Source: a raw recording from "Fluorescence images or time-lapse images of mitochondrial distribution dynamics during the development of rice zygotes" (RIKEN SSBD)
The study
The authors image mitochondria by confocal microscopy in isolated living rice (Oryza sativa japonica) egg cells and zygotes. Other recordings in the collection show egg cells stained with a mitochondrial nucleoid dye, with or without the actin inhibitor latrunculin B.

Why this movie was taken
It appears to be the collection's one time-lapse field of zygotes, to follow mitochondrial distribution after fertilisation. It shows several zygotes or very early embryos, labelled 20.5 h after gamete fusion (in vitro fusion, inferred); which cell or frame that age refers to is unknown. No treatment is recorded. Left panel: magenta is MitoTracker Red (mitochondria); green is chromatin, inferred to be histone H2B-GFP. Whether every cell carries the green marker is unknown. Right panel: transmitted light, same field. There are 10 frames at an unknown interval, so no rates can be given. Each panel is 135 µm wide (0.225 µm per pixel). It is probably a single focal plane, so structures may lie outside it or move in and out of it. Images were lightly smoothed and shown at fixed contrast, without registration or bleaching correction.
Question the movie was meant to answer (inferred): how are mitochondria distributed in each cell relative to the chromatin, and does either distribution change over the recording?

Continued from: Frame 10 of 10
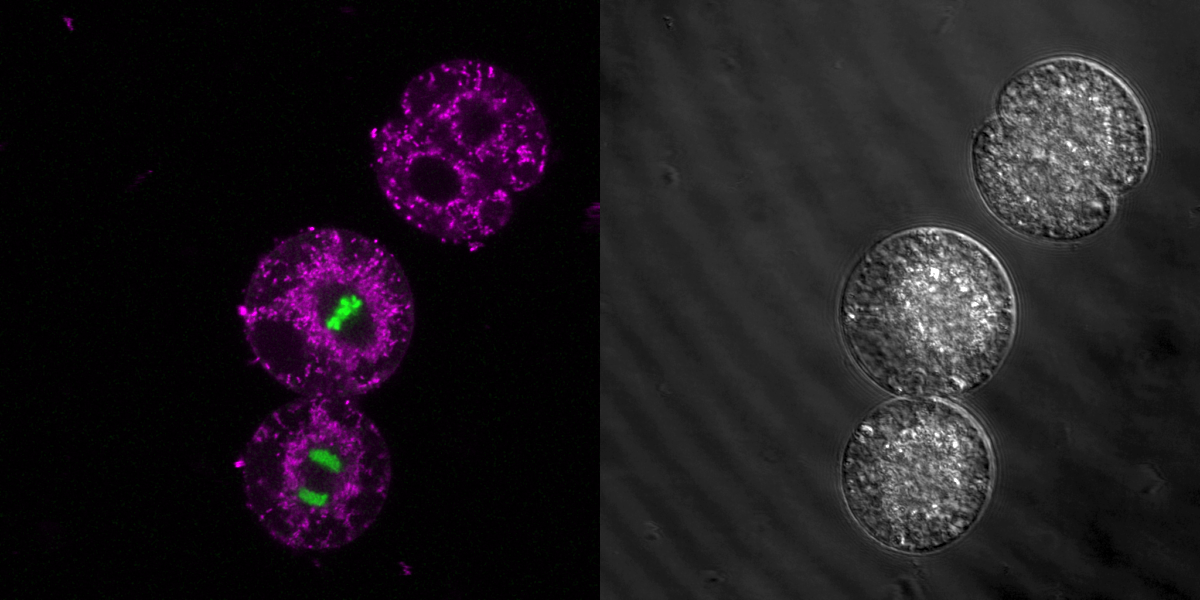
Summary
Plant mitochondria generally move along actin while microtubules separate the chromosomes, and here the two proceed side by side. Frame intervals are unknown, so times are frame numbers. The middle zygote began with a round nucleus and thread-like chromatin (frames 1–4), condensed its chromosomes (5–6), probably lost its nuclear envelope around frames 6–7 and gathered its chromosomes (7–8). It formed a nearly aligned plate by frame 10. Its perinuclear mitochondrial collar outlasted the nucleus but moved inward over the former nuclear rim, leaving a smaller, elongated mitochondria-poor zone, probably the spindle. The lowest zygote held a metaphase plate in frames 1–4, probably began anaphase in frame 5 and separated its chromatids to about 9.4 µm by frame 8, with no further separation. It was probably entering telophase by frames 9–10, while its mitochondria drew in beside the gap. The uppermost specimen, probably a two-celled embryo, kept two probable nuclei without detectable H2B-GFP while its mitochondria rearranged. Individual mitochondria repositioned throughout, although small focus shifts may contribute. Cytokinesis of the dividing zygotes was not seen.

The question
The movie answers this partly. Mitochondria surround but do not enter the nucleus (middle zygote, frames 1–6), and largely avoid the spindle region (lowest zygote, frames 1–10; middle zygote, frames 7–10). Chromatin changes greatly: the middle zygote goes from prophase to near-metaphase, the lowest from metaphase to late anaphase or telophase. Mitochondrial arrangement changes less, but it does change. In the middle zygote the collar closes in as the nucleus disappears. In the lowest zygote the distribution is steady in frames 1–6; MitoTracker signal beside the chromatid gap then rises, and the lateral cytoplasm thins, each by roughly a quarter by frame 10. A focus change in that cell cannot be excluded. A probable single plane, unknown interval, one cell per stage and no visible cytokinesis leave total distribution and inheritance unresolved.

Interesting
1. The lowest zygote's chromatid sets straddle nearly the cell's middle (frames 8–10): their midpoint lies only about 1 µm off centre along the division axis of a 35 µm cell, predicting daughters near 0.47:0.53. This need not conflict with unequal division, because two-celled rice embryos from in vitro fusion average only 0.43:0.57 in axis length (PMC5920335). Confidence is moderate for the position and low for the final ratio. Three-dimensional imaging through cytokinesis, measuring daughter volumes, would test this.

2. The middle zygote's nuclear profile stays the same or grows slightly through frame 5, then shrinks by about a quarter and turns oval in frame 6, just before its chromosomes gather. The nucleus may contract or deform as its envelope prepares to break down. Confidence is moderate for a real change and low for its cause, because focus may contribute. Volume imaging with nuclear-envelope and soluble nuclear markers would separate these.

3. The mitochondria-poor zone is smaller than the nucleus it replaces, is elongated before the plate forms, and ends nearly perpendicular to the plate (frames 7–10), so it is probably the spindle rather than leftover nuclear space. In dividing maize leaf cells, ER accumulates just beyond the spindle at metaphase and anaphase, and near the cell plate in telophase (PMC10360171). Spindle microtubules, such membranes or an actin cage could exclude mitochondria, and could also guide their gathering beside the gap in the lowest zygote. Confidence is fairly high for exclusion and low for mechanism. Microtubule, ER and actin markers, with brief latrunculin B or oryzalin treatment after breakdown, would distinguish them.

